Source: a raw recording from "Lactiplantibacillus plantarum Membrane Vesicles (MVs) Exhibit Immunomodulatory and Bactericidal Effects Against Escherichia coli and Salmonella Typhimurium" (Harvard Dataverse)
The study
The authors isolate membrane vesicles from a rat-colon strain of the bacterium Lactiplantibacillus plantarum, grown alone or after co-culture with E. coli or Salmonella Typhimurium. The collection's NanoSight NS300 nanoparticle tracking videos serve to size and count suspended particles; they contain no killing or immune assay.

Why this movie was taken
Per the file name, it is the sample from bacteria previously co-cultured with Salmonella. Vesicles were pelleted from filtered culture supernatant, resuspended in PBS, stored at -80 C and 0.22 um filtered; there are no cells. Single grey panel, taken to be scattered laser light; no label is reported. Particles are below optical resolution, so spot width, rings and saturated glare are optical effects, not size or shape, and scattering cannot tell vesicles from other particles. 239 frames, about 0.04 s apart, 0 to about 9.9 s (playback clock; real-time playback is inferred). No stimulus is recorded. Scale, dilution, temperature, camera settings and whether pump flow was on are unknown; counts and brightness cannot be compared between movies. The video was compressed, converted to grey, shrunk and corrected for an estimated horizontal stretch; repeated padding frames were removed.

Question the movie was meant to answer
How do the suspended particles move from frame to frame, and what sizes and numbers of particles does tracking give for this sample?

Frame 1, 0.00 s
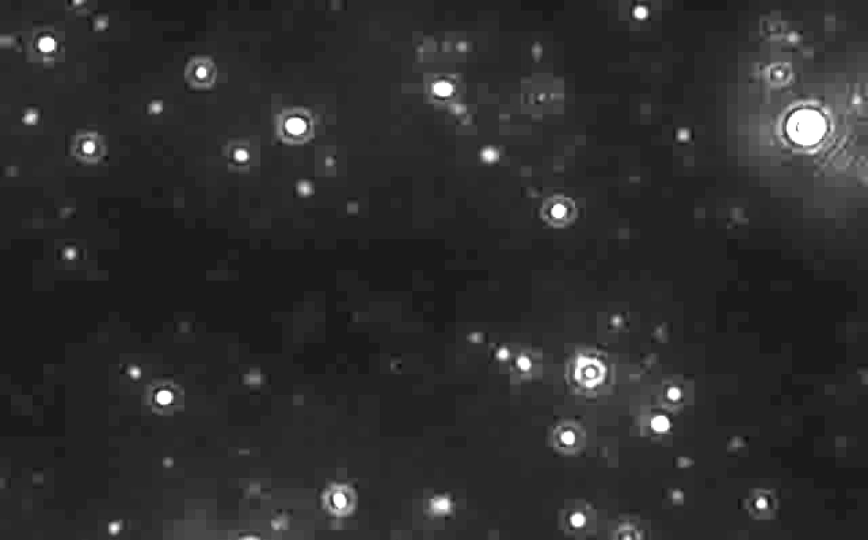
The system is a cell-free suspension of nanoparticles, presumably mostly membrane vesicles shed by Lactiplantibacillus plantarum after co-culture with Salmonella. In Gram-positive bacteria, other work shows that such vesicles bud from the cytoplasmic membrane and escape through a thick peptidoglycan wall, often where wall-cutting enzymes have loosened it, carrying lipids, proteins and sometimes nucleic acids. Here the producing cells are gone, so nothing is being secreted. Water molecules strike each particle from all sides and push it on a random walk, and smaller particles diffuse faster. Tracking uses that relation to convert step lengths into hydrodynamic diameters, provided any shared drift is removed, and counts particles in the lit volume to estimate concentration.

At this moment the particles are dispersed, with several dozen separate scatterers and no continuous clump. Their scattering ranges from barely detectable to one saturated particle, which suggests a mixed population, although depth in the beam also changes brightness and produces the rings. The brightest could be an aggregate formed after filtration, since freezing and pelleting can promote clumping. Some particles lie close together, but one frame cannot separate attachment from chance overlap. Protein aggregates, wall fragments or residual Salmonella vesicles would scatter too. Diffusion cannot be judged until the particles move.

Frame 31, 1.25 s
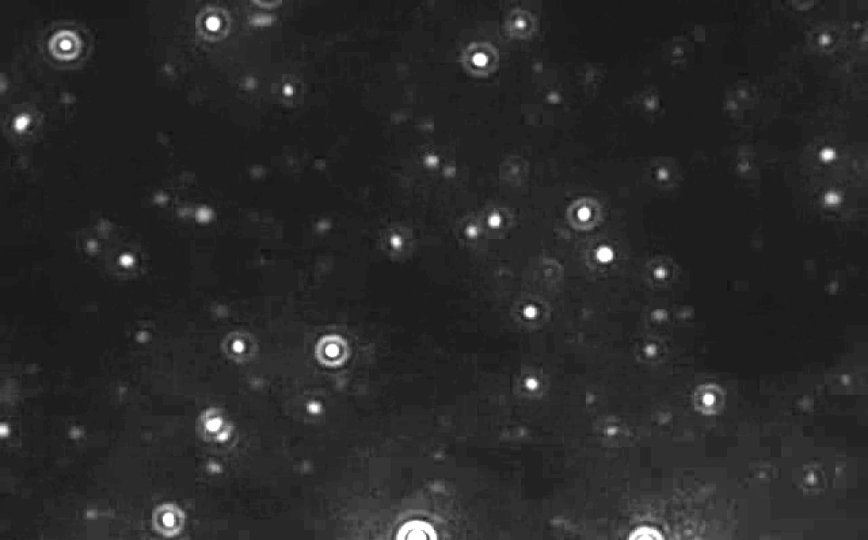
The suspended particles are being carried together by their fluid while each also jiggles on its own. Widely separated particles shift in the same direction at a similar pace throughout, so the shared part is bulk flow, from the pump, warming or settling fluid; nothing here can swim. On top of it, neighbours diverge: one close pair draws apart within about 0.2 s, so those two were near by chance, not bound. Once the shared drift is removed, the spread of particle steps grows in proportion to time, equally along and across the flow over the first 0.2 s, which is the mark of Brownian motion. A single random step is about as long as a single drift step, so sizing depends on subtracting the drift well.

Flow also replaces the sample, carrying the original saturated particle out while other strong scatterers enter, so counts must average over many frames. That particle dimmed and rebrightened on its way, and a scatterer at the lower edge floods its surroundings at 1.21 s and has subsided one frame later. Both weaken my reading of brightness as a sign of an aggregate; depth or rotation would do the same. Another strong scatterer dims into two touching spots that have travelled together briefly, a possible doublet, though overlap in depth remains possible.

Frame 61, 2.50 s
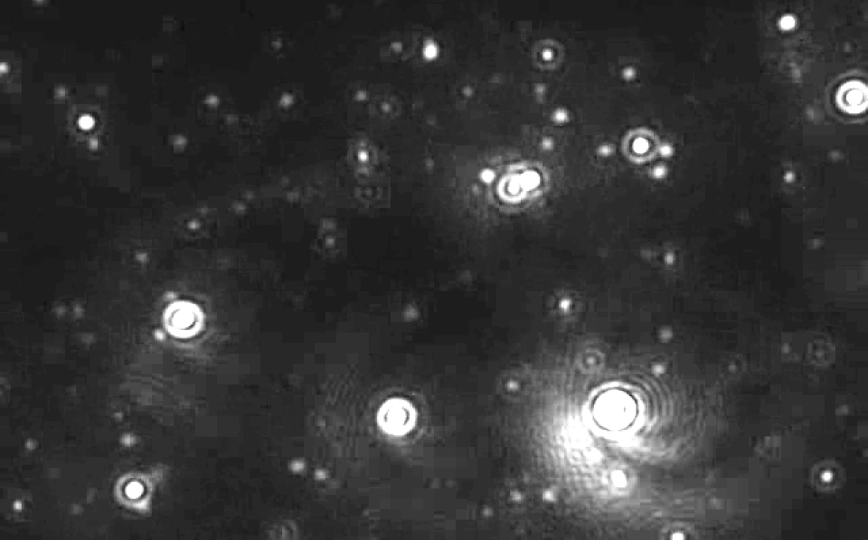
The same flow keeps carrying the suspended vesicles and other particles in one direction, while small changes in spacing between neighbours persist, so drift and probable Brownian motion still act together. No particle visibly bursts or fuses.

The possible doublet now looks more like a real, bound pair. It travels as one unit for the whole 1.25 s, merging into one intense scatterer, briefly showing two or more lobes near 1.87 s, then closing again. A tumbling aggregate would do this, although stacked particles sharing the flow could too.

Another strong scatterer enters with intense glare, weakens, then flares again without an obvious change in pace. That argues against growth and favours rotation of an uneven particle or a change of depth in the beam. Scattering rises steeply with size, so a few large particles, perhaps clumps formed on thawing, could dominate the light. Their glare may hide small vesicles nearby and lower the count.

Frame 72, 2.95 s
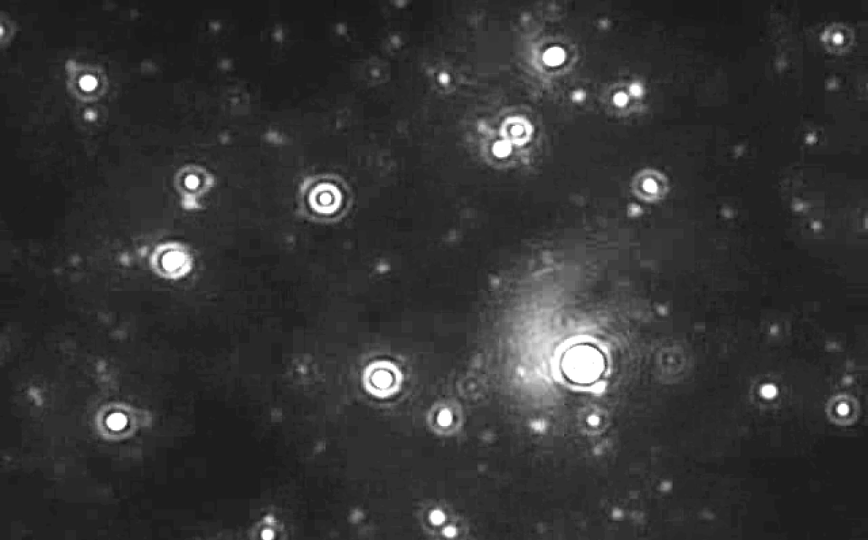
The suspended particles keep riding the shared flow, while the strongest scatterers flicker much faster than they travel. One falls from near saturation to a faint spot within a single 0.04 s frame, recovers, and does so twice more; its neighbour dims and flares repeatedly. Others brighten in the same moments, so the laser itself is not simply pulsing. The size of these particles cannot be changing back and forth this quickly. Tumbling of uneven particles now seems likelier than my earlier alternative of drifting in depth, because rotation of objects a few hundred nanometres across takes roughly milliseconds to tens of milliseconds in water.

The possible doublet supports this: it alternates between one saturated spot and two touching lobes at about 2.58 to 2.62 s and again near 2.87 s, with steady lobe spacing, and still travels as one. It is probably a rotating aggregate, and lobes far enough apart to resolve would suggest assembly after the 0.22 µm filtration. A separate pair nearby merges and reappears with its axis turned steeply, but one member is ringed and the other compact, so they probably lie at different depths and merely overlap. Such flicker could break tracks and disturb counts.

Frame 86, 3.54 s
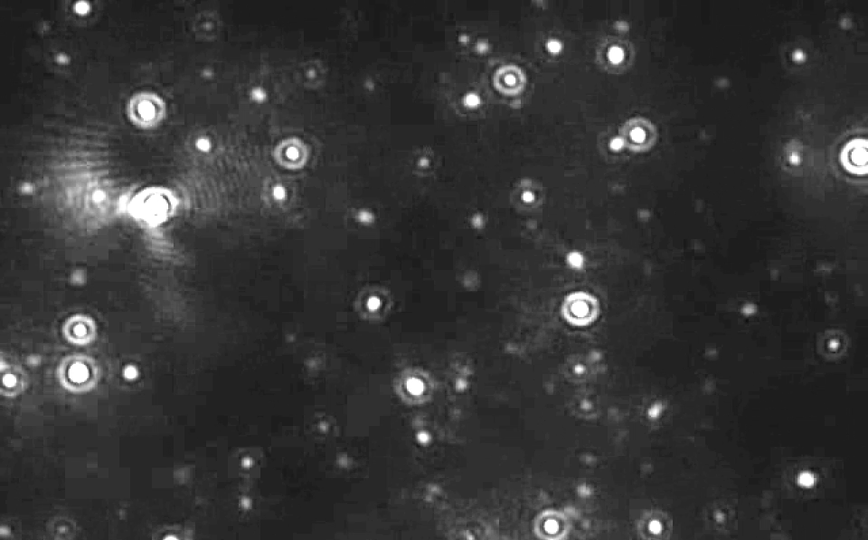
The suspended particles still drift together, but the light they scatter is being redistributed quickly. The particle that dominated the field peaks near 3.04 s, drops to an ordinary scatterer between 3.16 and 3.20 s and partly recovers, while staying with its neighbours. As its glare fades, several weaker particles beside it become distinguishable, which supports my idea that a strong scatterer can hide vesicles and lower the count. Its own dimming is probably reorientation or a change of depth, not material loss.

Brownian motion keeps rearranging neighbours: the compact and ringed particles that had overlapped draw clearly apart, which confirms they were never attached, while another pair closes up. Small differences in flow with depth could add to this. The doublet I have been following behaves differently. It shows two lobes whose axis swings from nearly level to steep by about 3.2 s and back to level by 3.3 s, then it flares as one. It has now travelled as one unit for more than 2 s, so a tumbling aggregate is the better reading, though overlap with interference would look similar.

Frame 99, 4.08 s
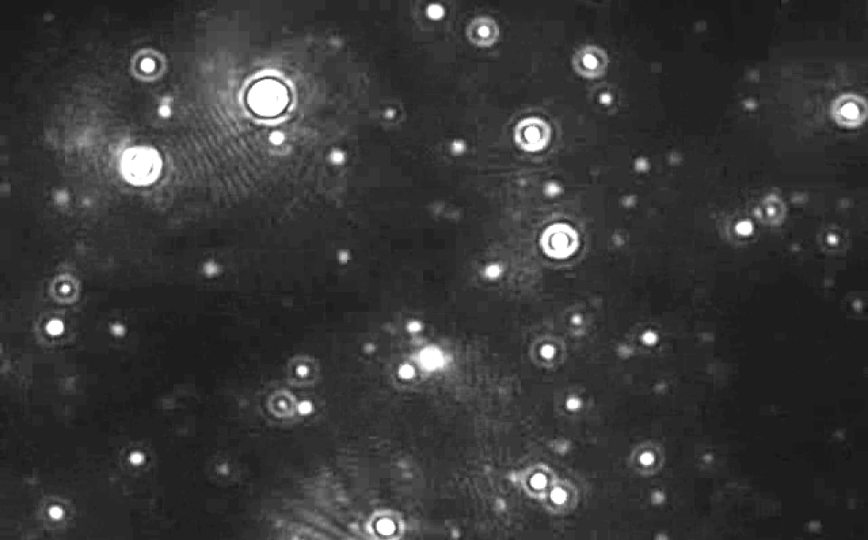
The shared flow continues, and closely spaced particles now separate the explanations I left open. One strong scatterer saturates near 3.70 s, almost vanishes by 3.83 s, then saturates again at 4.08 s, while the weaker particle riding beside it changes much less. Another strong particle farther away partly dims when this one first peaks. The light is therefore changing particle by particle, which fits tumbling of uneven particles, possibly aggregates, although movement through a patchy beam remains possible.

The pair that had closed up did not stick: one particle passes across the other, emerges on its far side and draws away. That was probably a chance overlap at different depths. Another close pair still travels together, but is unproven as an aggregate.

The strong scatterers also advance unequally, one covering roughly 60% of another's distance. Brownian motion alone could give a gap of this size in half a second, because even the brightest particles random-walk nearly as strongly as the rest. Steps do spread more along the flow than across it by the end of the interval, so depth-dependent flow probably adds a smaller share, and subtracting a single drift could bias sizing.

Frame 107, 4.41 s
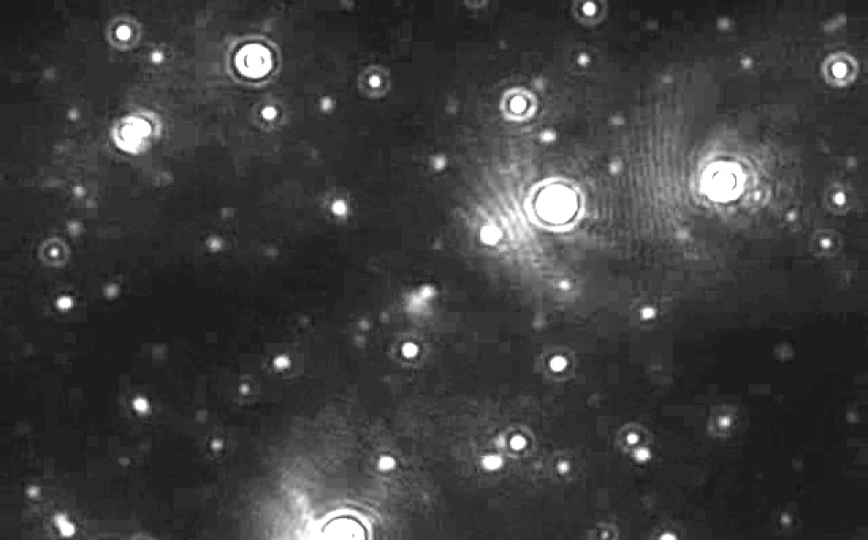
The suspension keeps drifting, and the speed of the flicker now argues against one explanation I left open. The saturated particle of 4.08 s is an ordinary scatterer one frame later, then brightens and dims again. In roughly 0.04 s Brownian motion should move a particle a few hundred nanometres across by only about half a micrometre, probably too little to leave the beam's depth. Reorientation of uneven particles fits better, and camera sampling may be missing part of it; interference between overlapping particles could also contribute. Two strong particles have different histories: one saturates at 4.24 s while the other stays moderate, then both are bright at 4.41 s.

Several neighbours prove unbound. One close pair roughly doubles its spacing, and a diffuse, lobed scatterer steadily outpaces the compact particle beside it, through differential flow or diffusion. Another strong scatterer repeatedly shows lobes while moving as one, so it remains a candidate aggregate. Another intense particle enters, continuing sample turnover.

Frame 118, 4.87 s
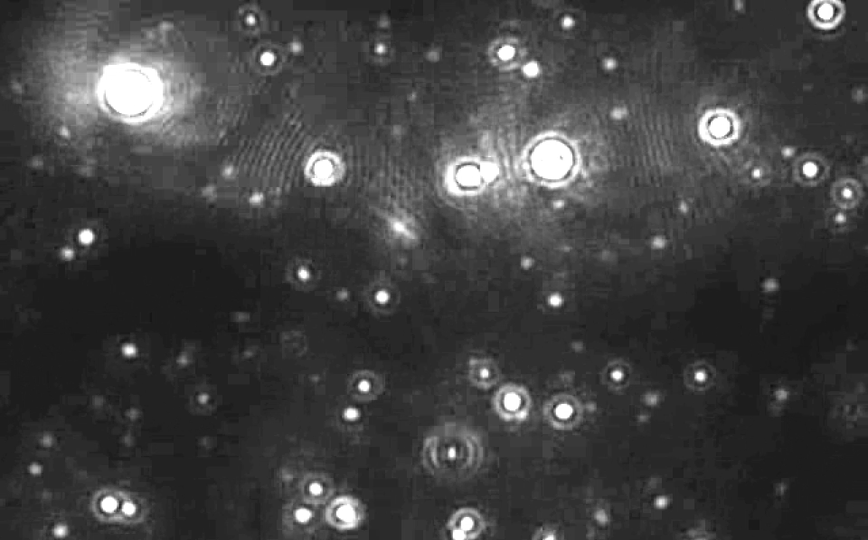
The suspended particles still drift together, and the flicker now weakens depth change as its main cause. One scatterer away from focus nearly disappears twice and returns in the same neighbourhood with rings of similar spread, so its depth probably changes little while its scattering swings, as expected if an uneven particle tumbles. Elsewhere, an ordinary particle becomes saturated by 4.58 s and then partly fades, while a saturated one fades to ordinary brightness over the same time. Momentary brightness is therefore a poor guide to size.

Beside the central particle, two spots touch, and the weaker swings from below its partner to its side between 4.70 and 4.87 s. That could be a rotating bound pair or one particle sliding past another. The diffuse, lobed scatterer also changes its axis while still outpacing its compact neighbour, which favours a tumbling aggregate. The central flare near 4.66 s briefly swamps nearby particles, a direct way to lose counts.

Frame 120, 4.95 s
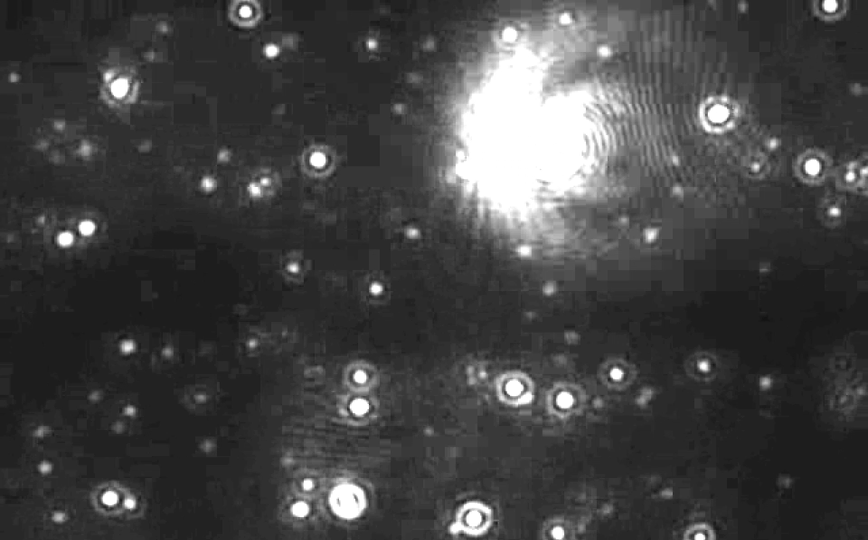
The suspension has not changed its contents, but one or more particles in the central cluster have suddenly sent far more light toward the camera. A huge flare appears within about 0.04 s, at 4.95 s, while most distant particles keep ordinary brightness, so a laser pulse is unlikely. Material cannot plausibly accumulate that fast, and nothing shows bursting or fusion. An uneven aggregate turning into a strongly scattering orientation, perhaps with interference from its neighbours, is the likelier cause, though the glare hides which particle is responsible.

The two touching central spots had drawn apart by 4.91 s, which weakens the rotating bound pair and favours one particle sliding past the other. The flare then swallows both and the strong scatterer beside them, interrupting their tracks. Meanwhile, a distant saturated particle drops to ordinary brightness within one frame and stays there, and the ringed scatterer fades from view. Shared drift continues, carrying most particles only slightly in these 0.08 s.

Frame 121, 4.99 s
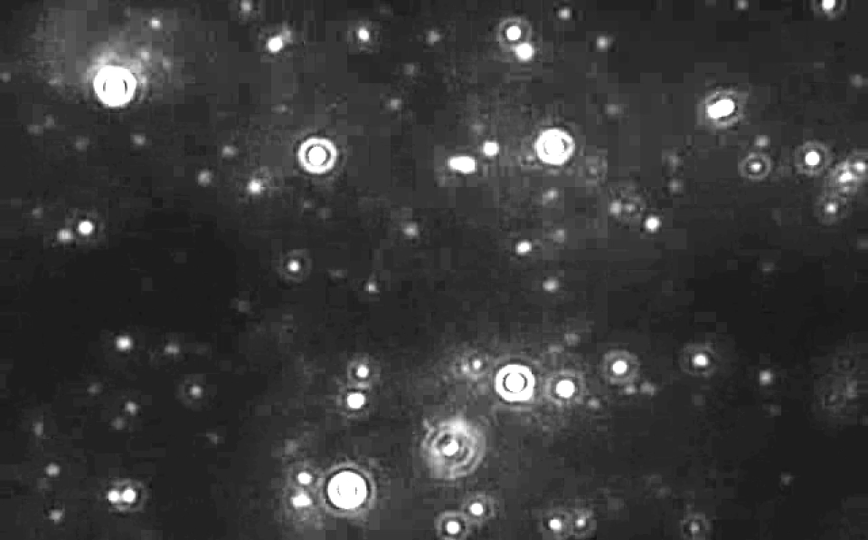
The central flare was a momentary scattering event, and the particles it covered are still there. By 4.99 s, about 0.04 s later, the glare has collapsed, leaving a saturated scatterer, a compact particle and an elongated one, with fainter particles around them. No spreading debris or void marks its place, so bursting is unlikely; an uneven aggregate briefly turned to a strongly scattering orientation still fits best. Identities cannot be carried safely through the glare, so the source remains unknown, and tracking probably has to restart here.

Three distant particles brighten to saturation in the same frame while another fades from strong to faint, so the flicker is again particle by particle. A ringed scatterer also emerges where almost nothing was detectable, showing that a single-frame count misses particles. Shared drift continues with unequal steps: one close pair separates while another tightens, consistent with Brownian motion plus differential flow.

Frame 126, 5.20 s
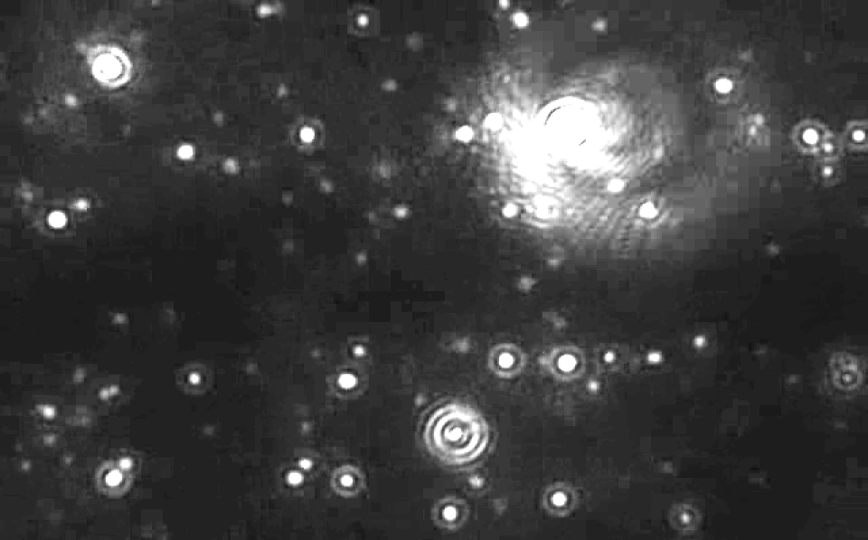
The central cluster has flared again about 0.25 s after the burst at 4.95 s, and this time the source can be narrowed. The compact and the formerly elongated particle remain distinct at the edge of the glare, so the likeliest source is the saturated particle beside them. It lies on the steady path of the scatterer that also flared near 4.24 and 4.66 s, and the faint ringed one next to it is a weaker candidate. It stayed bright until 5.16 s, then flared in one frame. A recurring burst fits an uneven aggregate that repeatedly passes through a strongly scattering orientation and argues further against rupture. Fringes in the glare show that scattered light is interfering, which could contribute.

The ringed scatterer lower down vanishes at 5.03 s, reappears by 5.12 s and brightens strongly by 5.16 s, while two saturated particles near it fade to ordinary brightness. Shared drift continues, but the ringed particle travels only about half as far as the pair just above it. Over so short a time Brownian motion alone could do this, with depth-dependent flow a possible addition.

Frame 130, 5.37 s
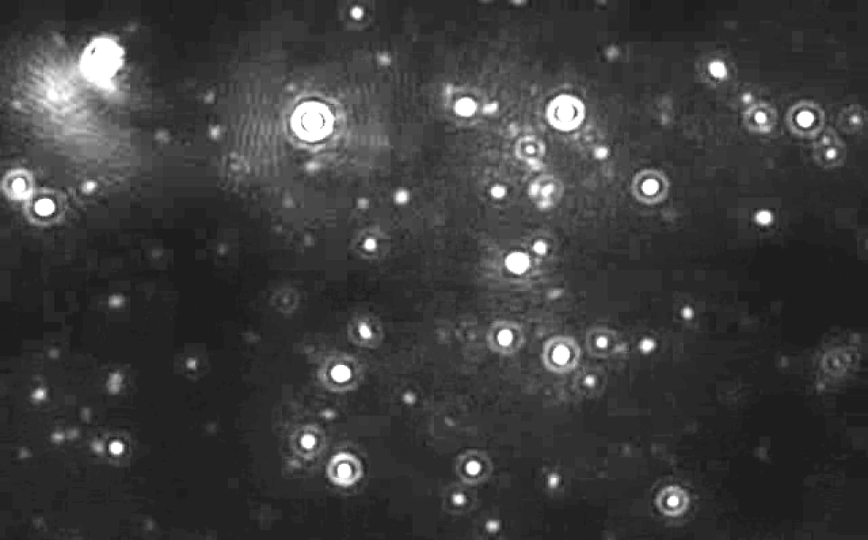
The suspended particles still share one drift, and light is again being redistributed among them. The central glare collapses by 5.24 s, leaving the saturated particle in place and the fainter ringed one weak beside it. At 5.28 s a smaller, fringed flare centres on the saturated particle, making it the likelier source, probably an uneven aggregate. A distant particle goes from ordinary to saturated at 5.24 s, is ordinary by 5.32 s, then saturates again. Below the cluster, a faint particle nearly disappears at 5.28 s yet saturates by 5.37 s. The ringed scatterer lower down is lost by 5.28 s, so single-frame counts are poor.

Two close pairs behave differently. One spreads apart, so it is probably unbound. The other, near the lower edge, keeps almost constant spacing while its axis swings from oblique to level by 5.28 s. It is therefore a candidate bound pair, though two independent particles could match this briefly.

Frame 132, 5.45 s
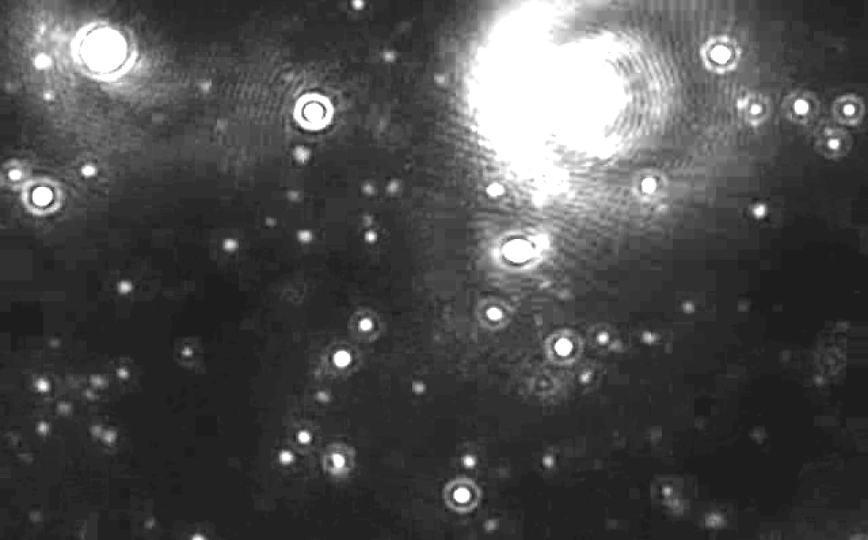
The suspension keeps its contents and shared drift while one cluster again sends a huge burst of light toward the camera. At 5.41 s one of its two strongest scatterers has dimmed to an ordinary spot while the other stays saturated; one frame later glare swallows both and the weaker particles around them. The burst has two overlapping lobes, but the flares of 4.24 and 4.66 s showed the same one-sided lobe beside a single particle, so one source is probably enough, namely the scatterer that stayed saturated. This is its largest burst so far. Fine angular structure in the light from a slowly turning, uneven aggregate remains a likelier cause than rupture or growth.

Just below, a saturated particle nearly vanishes at 5.41 s and saturates again at 5.45 s, while its close neighbour stays visible. Because it returns beside the same neighbour, it was almost certainly never lost, and such a gap could break its track.

Near the lower edge, two neighbours keep similar spacing but exchange brightness. They may be bound or merely drifting together, yet each varies on its own. A ringed scatterer nearby is conspicuous only at 5.41 s, another particle single-frame counts would miss.

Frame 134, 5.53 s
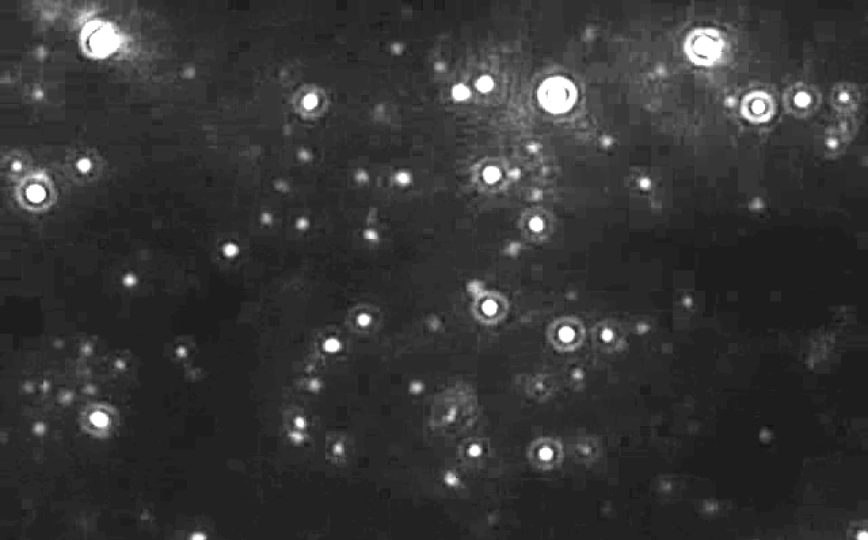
The central burst was again momentary, its particles survive, and its light is best assigned to one of them. By 5.49 s the glare shrinks to a single saturated scatterer, with fading fringes to one side where the larger lobe was; by 5.53 s two compact, ordinary particles are distinct on that side. Those two were present before the burst and are modest afterwards, while the saturated scatterer sits where steady drift would place the earlier flaring particle, so the larger lobe was probably its stray, interfering light. No debris spreads, again favouring an uneven aggregate over rupture.

Just below, two neighbours appear to trade brightness between 5.49 and 5.53 s. If they follow the shared drift, the strong one faded as its weaker companion brightened; a tracker choosing the brighter spot could record a false jump and bias sizing. Elsewhere, a faint particle in the lower cluster becomes strong by 5.49 s, while one far from the burst saturates at 5.53 s.

Near the lower edge, one close pair's projected spacing nearly halves as its axis steepens, consistent with independent Brownian motion, while a neighbouring pair turns with only modest spacing change and remains an unproven doublet.

